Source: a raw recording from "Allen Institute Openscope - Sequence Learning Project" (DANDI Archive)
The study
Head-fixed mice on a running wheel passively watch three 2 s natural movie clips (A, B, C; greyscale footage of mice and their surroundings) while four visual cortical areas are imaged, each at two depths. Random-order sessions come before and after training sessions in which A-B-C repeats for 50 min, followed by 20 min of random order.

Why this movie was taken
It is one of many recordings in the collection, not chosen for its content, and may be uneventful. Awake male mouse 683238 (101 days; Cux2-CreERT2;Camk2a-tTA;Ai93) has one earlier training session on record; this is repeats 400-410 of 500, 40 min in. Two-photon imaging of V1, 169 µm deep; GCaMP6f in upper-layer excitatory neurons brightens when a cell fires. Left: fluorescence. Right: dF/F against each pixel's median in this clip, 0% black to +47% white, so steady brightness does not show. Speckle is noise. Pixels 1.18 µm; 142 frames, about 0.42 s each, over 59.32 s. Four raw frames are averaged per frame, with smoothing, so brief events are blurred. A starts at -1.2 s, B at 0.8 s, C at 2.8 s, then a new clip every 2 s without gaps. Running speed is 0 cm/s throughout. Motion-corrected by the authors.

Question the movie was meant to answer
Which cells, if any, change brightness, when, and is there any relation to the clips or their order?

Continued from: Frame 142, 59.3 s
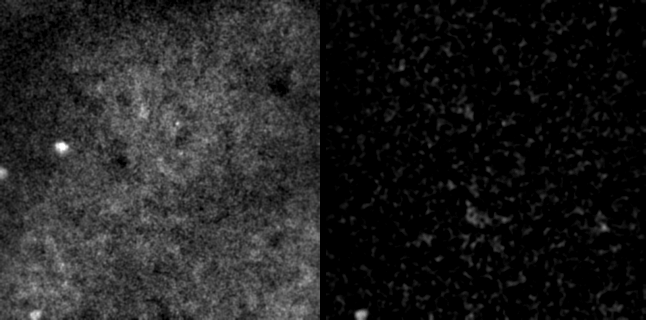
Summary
Upper-layer V1 neurons receive visual, local and feedback input. Spikes admit calcium, which GCaMP6f reports as brightening that fades as calcium is cleared. Over about ten A-B-C passes, small scattered groups of neurons fired briefly, usually for under a second, while most showed no detectable firing. The lower-edge neuron fired mid-A on five passes (0.0, 11.8, 18.1, 24.0, 36.2 s), and a cell near the upper-right dark gap late in A on six. Top-right-edge and upper-centre cells led B on six (1.7, 7.6, 13.5, 19.8, 25.7, 37.9 s). The central neuron followed on seven (2.1, 8.4, 14.3, 20.2, 26.5, 38.3, 56.4 s) and an upper-left cell in late B on five (2.5, 8.4, 14.7, 20.6, 56.8 s). An upper-right neuron fired 0.6-1.0 s into five C clips (3.8, 9.7, 15.6, 21.5, 33.7 s).

Most of this activity failed near 30-32 s, returned by 34-38 s, was absent from about 42 to 52 s and partly recovered by 56 s. Lasting adaptation is therefore unlikely; changing drive, arousal or gaze could contribute. The tissue stayed in register throughout, so focal depth is an unlikely cause. At the end (59.3 s), a lower-left border neuron was active early in A.

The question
Yes, several cells clearly change brightness, and a few do so at the same point in a clip: the lower-edge and upper-right-gap cells in A, the top-right-edge, upper-centre, central and upper-left cells in B, and the upper-right cell in C. Strong passes come mainly in the first 27 s; 31.6-32.0 s and 42-52 s show that the locking is unreliable. In other V1 recordings, natural-movie responses are likewise brief episodes, precise in time but variable in strength (PMC8397750).

Because the order never changes, this movie alone cannot separate tuning to a clip from learned sequence or anticipation. A random-order recording of what appears to be the same field two days later helps. A cell at the central neuron's position fired in all seven B clips, whether A, B, C or grey came before. A cell at the upper-right neuron's position fired in all six C clips, after A, C or grey. For these two, drive by the clip itself is sufficient. An added effect of learned order is not excluded.

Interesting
1. Several clip-linked cells fail together (about 29-32 s; again about 42-52 s), although other cells fire strongly at 42.5-43 s. A gaze or arousal change is plausible. Confidence is fairly high that the failures are shared and not due to movement out of focus, low on cause. Pupil and eye tracking would test it.

2. Diffuse dF/F tends to rise 0.5-1.5 s into B, yet its size does not follow the cell bodies: it reached about +6% with few active somata (31.6 s), but under +2% on a pass when the B cells fired (25.7 s). Two further recordings of this mouse also show a B-linked rise, one in random order. Clip-driven neuropil is the likely source, and in other work neuropil is more reliable than nearby somata (PMC5519560). Screen light that repeated with each clip would not vary so much, but dark-screen controls and axonal imaging are still needed.

3. Two left-hand cells stay bright while their dF/F hardly changes, mostly within about 5%. The brightest dims by a few per cent from about 42 to 57 s. They may hold excess indicator, perhaps in the nucleus, or sustained calcium. That they are unusual is fairly certain; why is not. High-resolution z-stacks, targeted electrophysiology and histology could distinguish these.

